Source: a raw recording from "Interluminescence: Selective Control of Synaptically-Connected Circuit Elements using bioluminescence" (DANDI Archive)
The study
The authors ask whether light from a luciferase released by presynaptic neurons can act on an opsin in their postsynaptic partners. In PV-Cre mice, somatosensory thalamus, which projects to barrel cortex, expresses vesicle-targeted slow-burn Gaussia luciferase (hPOMC1-26-sbGLuc, AAV, with dTomato). Cortical PV interneurons carry an excitatory opsin in one group of three mice and none in the other three.

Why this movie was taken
It is one recording of a set made in six mice to image emitted light while an electrode array recorded neural activity (not shown). This is an opsin-negative control: male, 119 days old, under isoflurane, barrel cortex under a saline-covered craniotomy with the electrode inserted. Coelenterazine, the luciferase substrate, was infused into the saline well; logged times are 76 to 196 s, but their match to substrate arrival is uncertain. One grey panel, wide-field EMCCD, no excitation light. Brightness is light from coelenterazine oxidation, not calcium or voltage; single cells are not resolved. Clip 0 to 1192 s, 150 frames about 8 s apart, each averaging 8 raw frames; specks removed, 1 px smoothing, fixed contrast, gamma 0.8, no motion correction. Scale not recorded; view may be rotated or mirrored.

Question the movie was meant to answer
Does light emission over the cortex change around coelenterazine infusion, and if so when, where and for how long?

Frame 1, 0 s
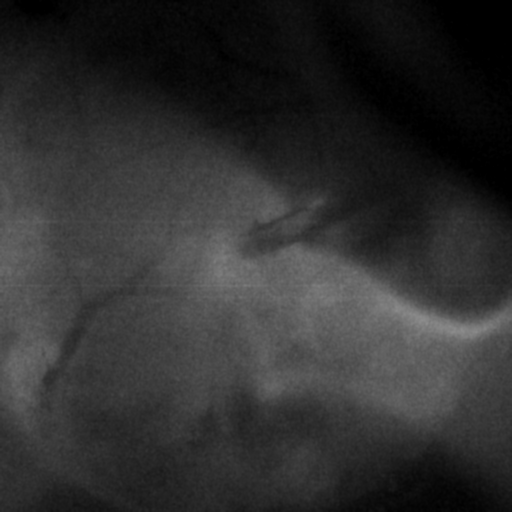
Thalamic neurons that project to barrel cortex carry sbGLuc in this mouse, targeted by the hPOMC1-26 sequence to their synaptic vesicles, so the enzyme should sit in their cortical axon terminals. In mouse barrel cortex, VPM axons are densest in layer 4 and POm axons in layers 1 and 5A (PMC6924959), so some terminals could lie near the surface. Gaussia luciferase needs only coelenterazine and oxygen, not ATP. Vesicle fusion would expose it to substrate in the cleft, although coelenterazine also crosses membranes and could feed enzyme still inside terminals. Light could therefore report substrate supply and enzyme amount as much as release. The PV interneurons carry no opsin, so any emitted light has no engineered receiver here. The experiment asks whether the cortex lights up once coelenterazine diffuses down from the saline well.

The logged infusion begins only at 76 s, yet the field already has a dim, uneven glow that outlines the preparation, including a bright curved rim that is probably a fluid or tissue edge. Companion recordings from four other mice are nearly dark at this stage, so ordinary stray light is unlikely to explain it all; coelenterazine that leaked in early or remained from before is a plausible source, though one frame cannot prove it. A dark curved line across the paler tissue is probably a surface vessel, whose haemoglobin absorbs light, and the paired dark shafts are probably the inserted electrode. This is the starting level for judging any rise.

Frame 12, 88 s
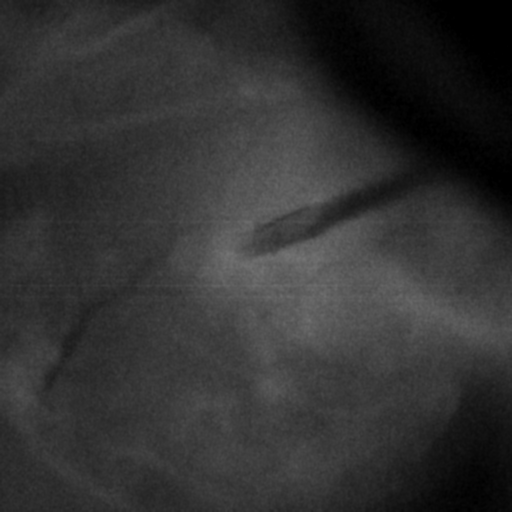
The thalamic terminals show no clear new light output yet, and the glow present before infusion has been fading. Over the first 72 s the cortex away from the moving fluid edges loses roughly 10 to 25% of its light, and the vessel's shadow weakens with it. A reaction using up coelenterazine already there would do this; constant outside light would not, although a thinning fluid layer might. Meanwhile the curved rim and the pale band beside it shift slowly, as a creeping saline meniscus would.

From 80 s, just after the logged infusion start, the rim breaks up, and by 88 s the dark zone around the electrode has become pale and surface on the far side of the shaft has come into view. Fluid entering the well has probably flattened the meniscus, changing how existing light bends and scatters. Luciferase output should add light over expressing cortex, yet the tissue beside the vessel stays similar or dims, so I read this mainly as redistribution. A weak contribution from new substrate, including its own non-enzymatic oxidation, cannot be excluded.

If this fluid carries coelenterazine, it would probably need minutes to diffuse to layer 4, though superficial terminals could be supplied sooner. The electrode now looks like one continuous shaft, so the earlier "paired" shafts were probably partly a refraction effect. With the optics changed, the 0 s level no longer applies point by point across the field.

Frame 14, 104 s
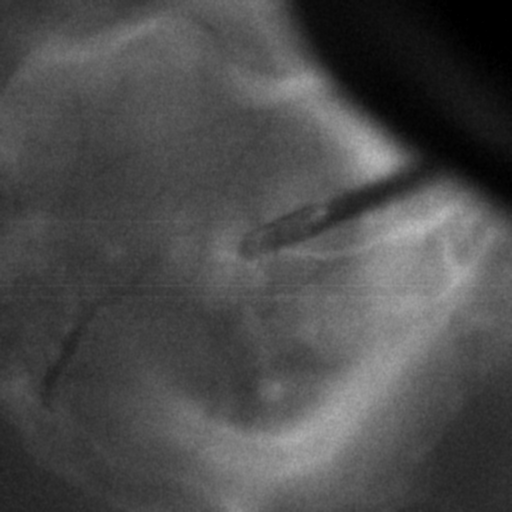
The preparation now gives off more light overall, but probably not yet mainly from thalamic terminals in layer 4. At 96 s the gain is strongest beside the outer electrode shaft and in a curved band around the exposed surface. By 104 s that band is brighter and a second bright margin has formed across the shaft. The tissue at the electrode tip and beside the vessel gains little, although this is where light from deep terminals might show.

Wispy bright edges near the shaft change shape within 8 s, far too fast for axons but as expected of moving fluid. Coelenterazine is probably mixing through the well and glowing by non-enzymatic oxidation, perhaps helped by sbGLuc that has leaked into surface fluid. The upper stretch of the vessel loses contrast by 104 s, which fits light added above it. Refraction alone now explains less, because brightening outweighs dimming, but a moving meniscus could still focus stray light at the margins.

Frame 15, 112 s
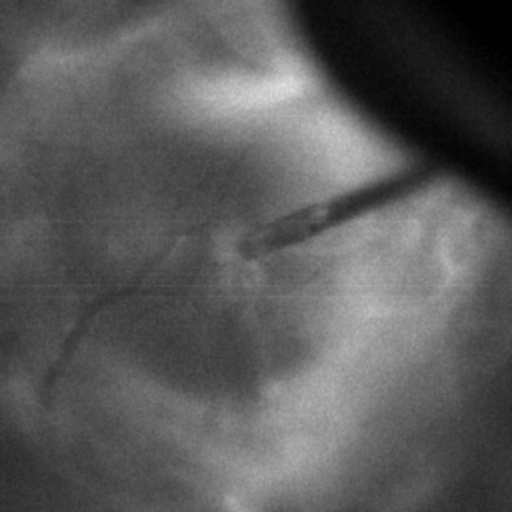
The light-emitting reaction is still growing, but its pattern follows fluid mixing rather than the thalamic terminal field. In 8 s the glow beside the outer shaft strengthens and widens toward the exposed cortex, a second patch near it becomes the brightest area, and the curved band spreads inward. The sharp wisp below the shaft blurs away. A small molecule diffuses only tens of micrometres through brain tissue in that time, so flow in the well is the likelier carrier, with coelenterazine oxidizing in solution or meeting leaked sbGLuc.

The cortex between the vessel and the band stays comparatively dim, so terminals there give no clear output, though weak emission could be hidden. The vessel's upper stretch is dark again and traceable toward the electrode. My earlier reading of its fading as light added above it should be narrowed to a passing veil of fluid. Haemoglobin would darken the vessel against either tissue emission or backscattered well light, so its return does not identify the source.

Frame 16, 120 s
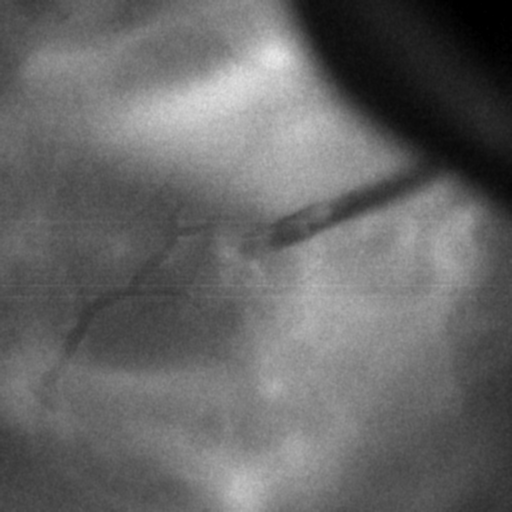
The light-emitting reaction keeps spreading inward over the cortex, still in a pattern set by moving fluid. Within 8 s the glow beside the outer shaft becomes a broad sheet reaching toward the electrode tip. The opposite band also advances, so the dim cortex between it and the vessel shrinks to a patch with a fairly sharp border. Terminals fed by diffusion should brighten gradually and stay in place, so substrate-bearing saline is probably sweeping in, glowing by non-enzymatic oxidation or with leaked sbGLuc. The last part of the shaft has paled, as if luminous fluid now lies over it, although refraction could also blur it.

The vessel is now sharper, with side branches traceable near the electrode tip. Haemoglobin would stand out this way if tissue emission had begun beneath it, but the cortex around it has hardly brightened. Clearer fluid above, or more well light scattered back from the tissue, explains it better. Output from thalamic terminals remains unproven.

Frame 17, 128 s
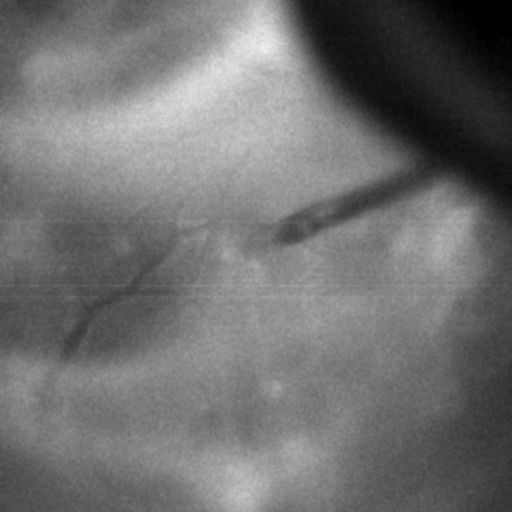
The glowing fluid is closing over the cortex from several sides, and thalamic terminals still give no light of their own that I can separate from it. The dim area around the vessel shrinks as the sheet beside the outer shaft advances across the vessel's upper end and the opposite glow moves toward its middle. That second border shifts by several vessel widths in 8 s. For any plausible surface vessel this is too far for coelenterazine to diffuse through tissue, so flow in the well remains the better explanation.

The rise is not uniform: cortex flanking the electrode shaft dims by about a tenth, while the area just beyond the tip gains about a third and cortex beside the vessel as much or more, as expected if luminous saline is being redistributed. The vessel's central stretch stays dark and sharp, with a small fork visible, while its lower end fades under the advancing glow. Haemoglobin absorption is therefore probably being veiled from above. A few small bright spots stay fixed beside the vessel, but they were already present and could be scattering tissue rather than sbGLuc output.

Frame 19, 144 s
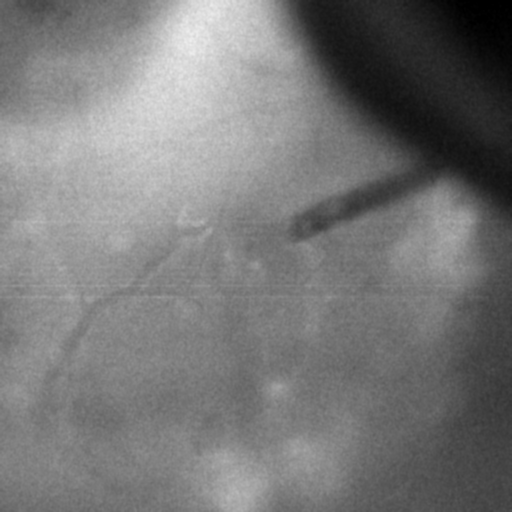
The dim pocket over the cortex has now filled, most likely because mixing has spread light-emitting saline across it. The pocket shrinks away from the electrode: by 136 s the vessel's upper stretch has already lost contrast while its lower stretch is still dark, and by 144 s the whole vessel lies in a pale, fairly even field. If thalamic terminals beneath the vessel had supplied this light, haemoglobin should still cut out a similar fraction of it. The vessel instead pales with its surroundings, which points to light added above it, although tissue scatter could also fill it in.

The vessel's lower end is traceable again, so its fading at 128 s was probably partly a passing fluid edge. Small bright marks at its upper end stay in place and look sharper, as scattering tissue would. Beyond the electrode tip the cortex dims slightly, so the light is still being redistributed. Terminal output may be present but remains hidden.

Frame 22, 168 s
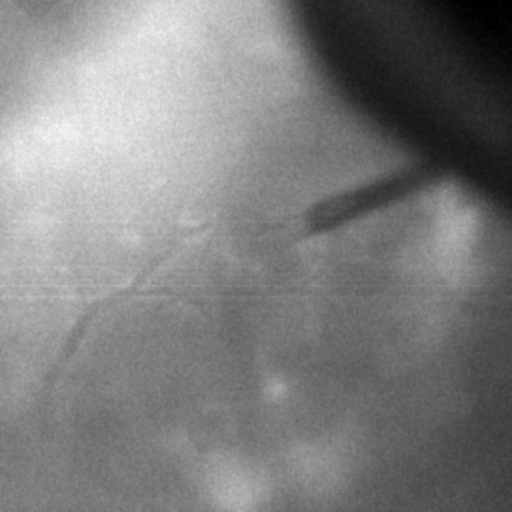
Light production still follows the fluid over the cortex, so thalamic terminals are not yet a demonstrated source. Over 24 s the strong glow spreads steadily away from the outer electrode shaft into the previously dim far corner. Its brightest part ends up at that far margin, while the area nearer the electrode fades somewhat. sbGLuc in fixed axon terminals could brighten in place but could not migrate, so flow is probably carrying oxidizing coelenterazine, perhaps with leaked enzyme, across the well. The logged infusion is still running, which could drive this. The evenness at 144 s was therefore a passing stage of mixing, not an endpoint.

The shaft's visible end seems to draw back by 168 s and the vessel gains a slight kink, while the bright marks at its upper end blur. A changing fluid surface probably bends or veils these structures, though slight electrode movement is possible. The isolated bright spot and paired patches beyond the vessel hold their positions. They may be fixed emitters or scattering tissue, and this interval cannot tell which.

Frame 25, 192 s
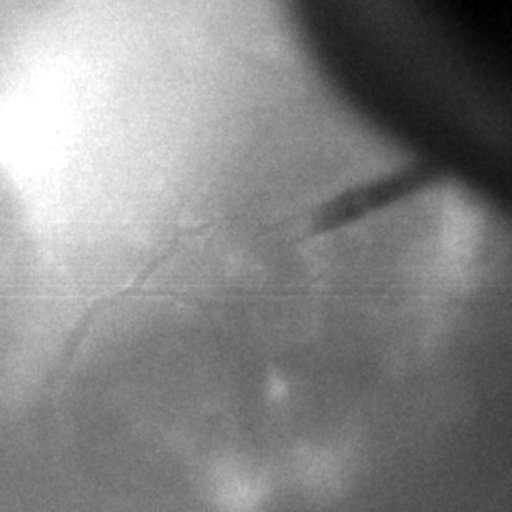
Light production is now concentrating at the far margin of the exposed cortex, probably where fluid carries the most coelenterazine or where it meets leaked sbGLuc. The glow there rises at each step until it exceeds the display range, so its true peak can't be read. Unlike before, the brightest part stays roughly in place while it grows. A fixed population of thalamic terminals could do that too, so position alone no longer argues against them. But the borders of the glow move: the dim far corner brightens, while a sharp dark edge cuts in along the opposite flank by 192 s. Moving fluid or a curving meniscus that focuses light explains that better than terminals deep in scattering tissue.

Glow also spreads along the vessel's lower stretch, which loses contrast, while cortex farther from the vessel changes little or dims slightly. The isolated spot and paired patches hold position without brightening, so they give no sign of growing sbGLuc output despite the strong light nearby.

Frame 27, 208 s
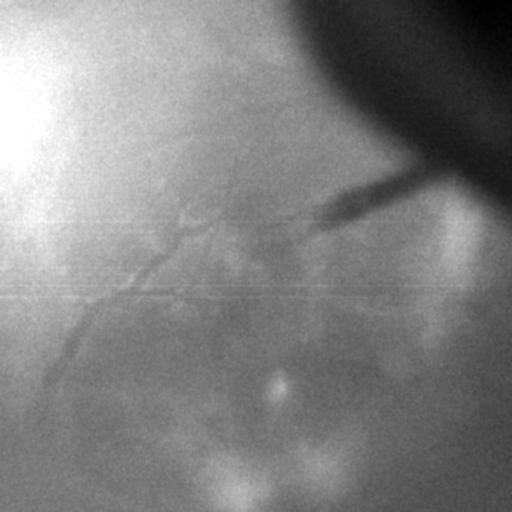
The light-emitting fluid is now withdrawing from the exposed cortex, just as the logged infusion ends at 196 s. The glow's saturated core shifts outward to the far margin by 200 s and shrinks by 208 s, while the sheet between it and the electrode dims, as does the glow along the vessel's lower stretch. The end of inflow may let the saline settle or drain outward, although the timing match is uncertain. Consumption of coelenterazine could also dim the light, but it would not by itself shift the glow sideways.

The dark edge on the opposite flank at 192 s has filled in by 200 s, so it was probably a passing fluid boundary. The vessel and the fork at its upper end regain contrast as the glow retreats, which supports light having been added above them. The isolated spot looks slightly sharper and the paired patches change little. None of this shows sustained sbGLuc output from thalamic terminals.

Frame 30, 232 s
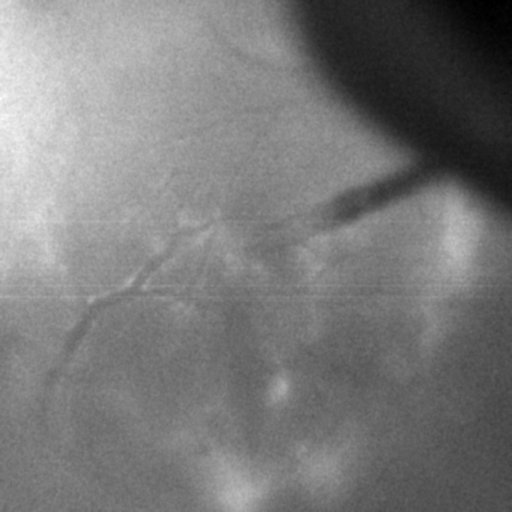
The light-emitting reaction over the cortex is running down, most strongly where it had been brightest. The far-margin glow loses its saturated core by 224 s and keeps dimming to 232 s, and the sheet between it and the electrode fades too. The total falls, but not everywhere: cortex close beside the shaft holds its level, and a patch at the exposed edge across the shaft gains a few percent. So falling supply probably dominates, with the logged infusion over and coelenterazine being oxidized, diluted or drained without replacement, while slow mixing still carries some luminous fluid toward the electrode side. Luminous fluid leaving the view could contribute.

As the veil thins, surface anatomy returns. The vessel sharpens, a fine branch becomes traceable near its upper fork, faint lines that may be small vessels appear across the sheet, and the electrode's pale end can be followed toward the vessel. Less overlying light or a flatter fluid surface would explain this. The cortex around the vessel shows no delayed rise, so thalamic terminals still give no separable sbGLuc signal, although diffusion to layer 4 may need longer.

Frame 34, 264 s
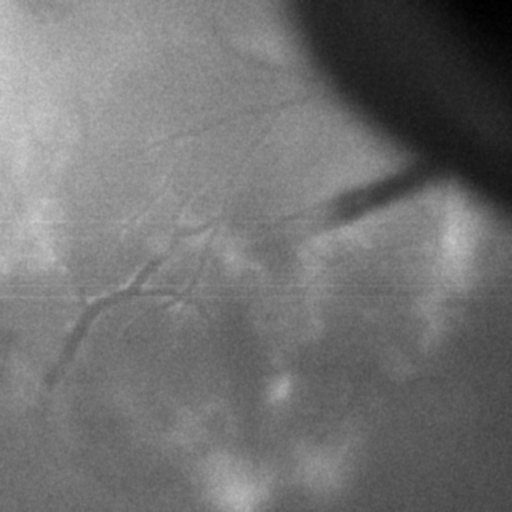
The light-emitting reaction keeps running down over the cortex, with no second rise that would mark coelenterazine reaching thalamic terminals. The far-margin glow dims gradually from step to step, as expected if substrate left in the well is being consumed or diluted, though slow outflow would look similar.

What remains there is patchier and its inner edge near the vessel holds its place, unlike the moving borders during infusion. Fixed tissue is therefore probably shaping this residual light, by scattering or by sbGLuc emission; steadiness alone can't separate the two.

Surface circulation is emerging from under the veil: the 232 s faint lines now form continuous thin branches, which supports reading them as small vessels, and a branch from the upper fork reaches down to the side branch. Haemoglobin needs light behind it to stand out, but well light returned by the cortex would do as well as terminal output. The isolated spot and paired patches stay steady while the far margin fades, so they don't share its decline; stray light on scattering tissue or slow local emission could explain that.

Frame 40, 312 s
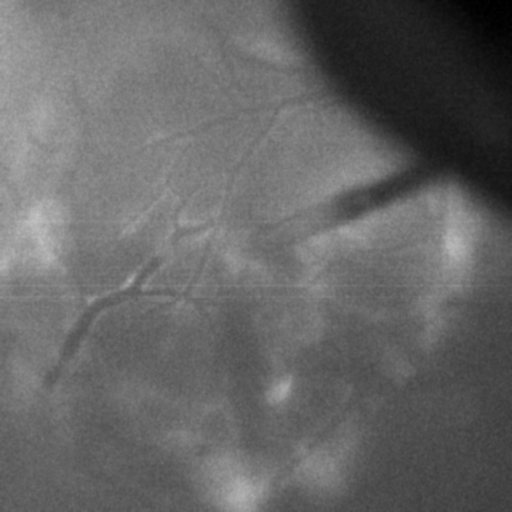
The light-emitting reaction keeps running down slowly and thalamic terminals still show no separable sbGLuc output. The sheet beside the outer shaft and the far margin lose diffuse light gradually over 48 s, without a moving front, so loss of coelenterazine by oxidation or dilution explains this better than renewed bulk flow. No patch of cortex brightens to suggest substrate arriving at layer 4, although light from that depth would be weak and blurred.

The far-margin glow shrinks to compact patches that hold position as the haze around them fades. Two components are probably present: declining light in the fluid and a steadier pattern set by tissue, either scattered stray light or local emission.

Surface vessels now form a branching network from the upper fork toward the outer shaft, and the electrode's pale end reaches almost to that fork. Their clarity fluctuates between neighbouring moments, so a changing fluid surface probably contributes alongside the thinning veil; this is not evidence of altered blood flow.

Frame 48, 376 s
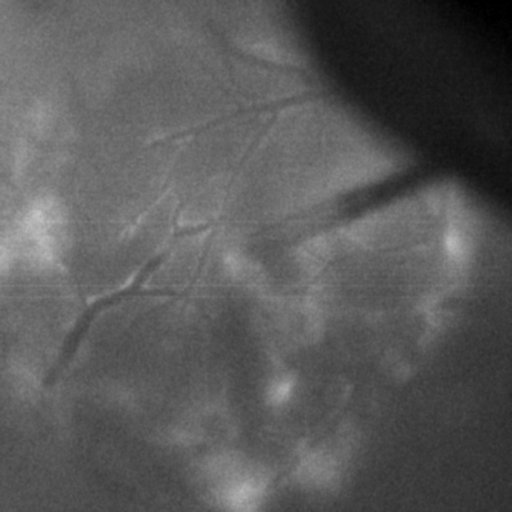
The diffuse light-emitting reaction keeps running down, while a second source fixed to the tissue holds up and so stands out more. The sheet beside the outer shaft and the haze across the far corner lose roughly 15 to 30% of their light in 64 s, with no moving front, as expected if coelenterazine in the saline is being oxidized or diluted. The compact far-margin patch, isolated spot and paired patches stay in place and lose at most about 5%.

This weakens two options. If these patches only scattered well light, they should fade with it. If they only scattered constant outside light, they should be about as bright as just before the infusion, yet they are now roughly three to seven times brighter, which a change in fluid optics would struggle to supply. Local light production from coelenterazine that has reached the tissue fits better. sbGLuc could be its enzyme, in thalamic terminals or released and leaked at damaged surface, but coelenterazine also glows without luciferase when it meets superoxide in cells (PMC4709142).

The small vessels toward the outer shaft darken and sharpen as the haze thins. A small bright area next to the electrode tip also becomes more distinct, but this may be sharpening rather than new output.

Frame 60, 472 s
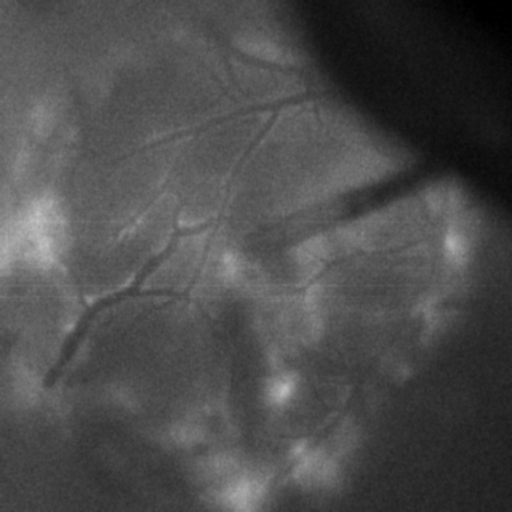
The light-emitting reaction in the fluid keeps running down, while the tissue-fixed sources persist and partly strengthen. Diffuse light falls by about a fifth over 96 s across the sheet beside the outer shaft and the cortex below the vessel, and by more in the far corner, as continued oxidation or dilution of coelenterazine would predict. Against that fall the isolated spot and the inner paired patch gain about 8%, the far-margin patch is unchanged, and the outer paired patch loses about 5%. Constant stray light would not do this; continuing local oxidation of coelenterazine in tissue, by sbGLuc or without it, fits better, though changing fluid optics could shape gains this small.

Surface vessels darken further relative to the tissue, and thin branches emerge beyond the electrode and near the paired patches. The amount of light the main vessel removes stays about the same while its surroundings dim, so most of the lost light probably lay above it. A broad, blurred dark band beside the isolated spot deepens; it may be an out-of-focus vessel or a tissue fold.

Some coelenterazine could by now have diffused several hundred micrometres, yet no broad cortical area shows a delayed rise. Weak, scattered light from thalamic terminals remains possible but unproven.

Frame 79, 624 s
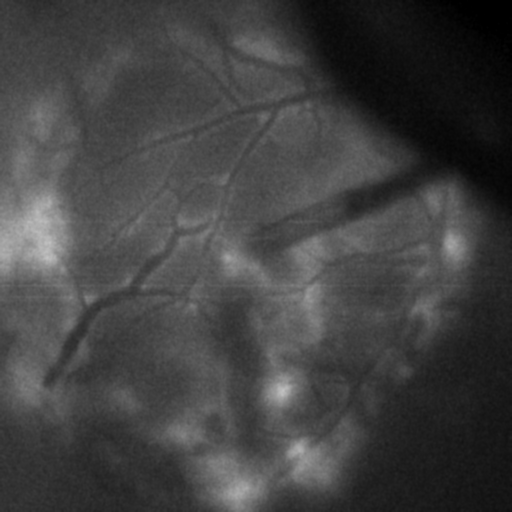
The diffuse light-emitting reaction keeps fading, more slowly now, as expected once most coelenterazine in the saline has been oxidized or diluted. The cortex between vessels loses roughly 10 to 20% over 152 s without a moving front, while the far-margin patch and isolated spot gain a few percent and the inner paired patch about 13%. Local coelenterazine oxidation in the tissue, with or without sbGLuc, remains the better candidate for these fixed sources, and fading of the haze around them explains part of why they stand out.

Surface vessels form a fuller network, including branches that curve past the isolated spot, and the electrode tip sharpens. The main vessel now removes nearly a third more light than at 472 s, although its surroundings are dimmer and it is no wider. Its shadow can deepen this way if more light comes up from beneath it, or if less light is scattered across it by the fluid above. The first would be a slow tissue signal, the second only optics, and one vessel cannot decide between them.

Unless it was consumed or blocked on the way, some coelenterazine could by now have reached layer 4. The lack of a broad rise in brightness argues against a large thalamic terminal signal, though not a weak, scattered one. The blurred dark band keeps its place and lean as it deepens, which favours a fixed structure.

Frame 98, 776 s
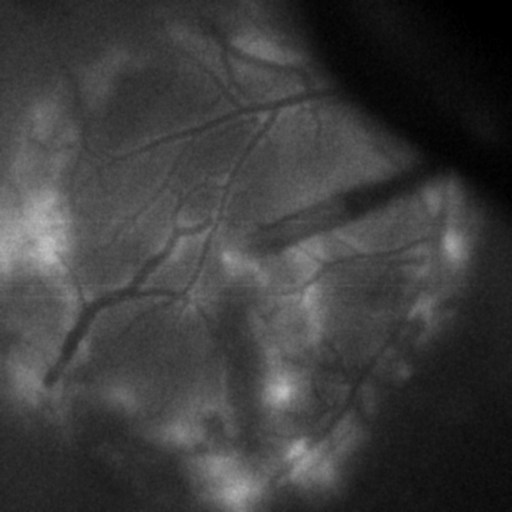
The diffuse light reaction has nearly levelled off over the exposed cortex, without a front, though the far corner still loses about a third in 152 s. Cortex between the vessels darkens by up to about 12%, and tissue beside the main vessel's lower stretch brightens slightly. The far-margin patch, isolated spot and paired patches hold position within about 5%. That slow tail fits fluid with nearly exhausted coelenterazine over tissue that still makes some light; a steady stray background may add to it. A large delayed signal from thalamic terminals looks less likely still.

Surface vessels account for most of the visible change. The branch linking the upper fork to the side branch becomes dark and continuous, and a vessel crossing toward the far margin can be followed into a curved connection there. Fine branches converge where the side branch ends, perhaps where a vessel enters or leaves the cortex. The shadow of the main vessel deepens by about a sixth and that of the side branch by about a third, with little or no widening, so dilation is not needed. Clearer saline would do this, as would more light rising from the tissue beneath. The blurred dark band persists in place.

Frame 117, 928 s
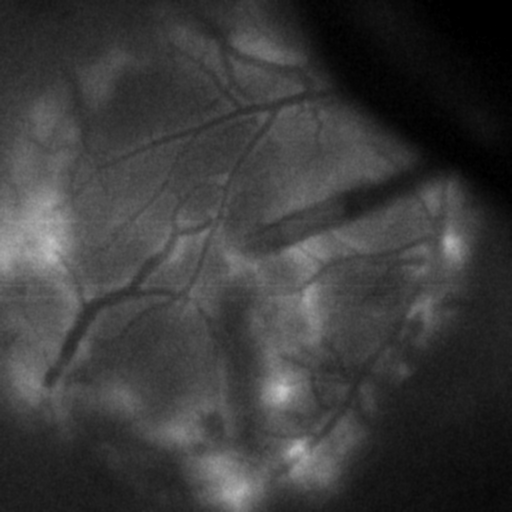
The diffuse light reaction has reached a near plateau, with no front over 152 s. The isolated spot and outer paired patch hold within about 3%, while the inner paired patch fluctuates and the far-margin patch and the cortex below the vessel slip by about 4 and 10%. A weak, slowly declining oxidation of coelenterazine in the tissue fits this mixture better than constant stray light, but the enzyme, if any, is not identified. Thalamic terminals still give no separable signal.

One local source differs: the small bright area beside the electrode tip loses about a fifth of its light, mostly after about 824 s. Substrate could be running out at tissue damaged by the electrode, but the tip's dark image also reaches slightly farther and the surface anatomy drifts very slightly, so refraction or small movement could equally reduce it.

Surface vessels sharpen near the isolated spot and paired patches. The vessel crossing toward the far margin still runs into its curved connection, which has lost contrast but not its course. Vessel shadows deepen a little more without much change in width.

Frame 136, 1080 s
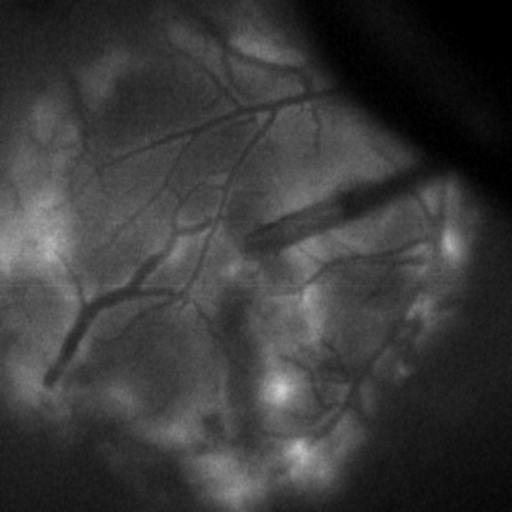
The diffuse light reaction stays near its plateau in total, but the balance between tissue-fixed sources changes over 152 s. The isolated spot and the cortex close beside the electrode shaft each gain about 8%, and the inner paired patch about 6%. The outer paired patch loses nearly a quarter, and the far-margin patch about 7%, well beyond their usual flicker. Constant stray light would not vary in opposite directions; local coelenterazine oxidation rising in some places and failing in others could, and so could slow movement of the fluid surface. Nearly 15 minutes after the logged infusion ended there is still no broad delayed rise. The small gains could include sbGLuc output from superficial or deeper terminals, but nothing here separates that from optics.

The bright area beside the electrode tip keeps fading until it is a more compact spot slightly farther from the shaft. The shift in position favours refraction or slight movement as part of the cause.

Surface vessels stay sharp. The vessel passing the isolated spot and the curved branch beneath the spot keep their courses, though the branch varies in contrast from moment to moment, probably through shifting saline.

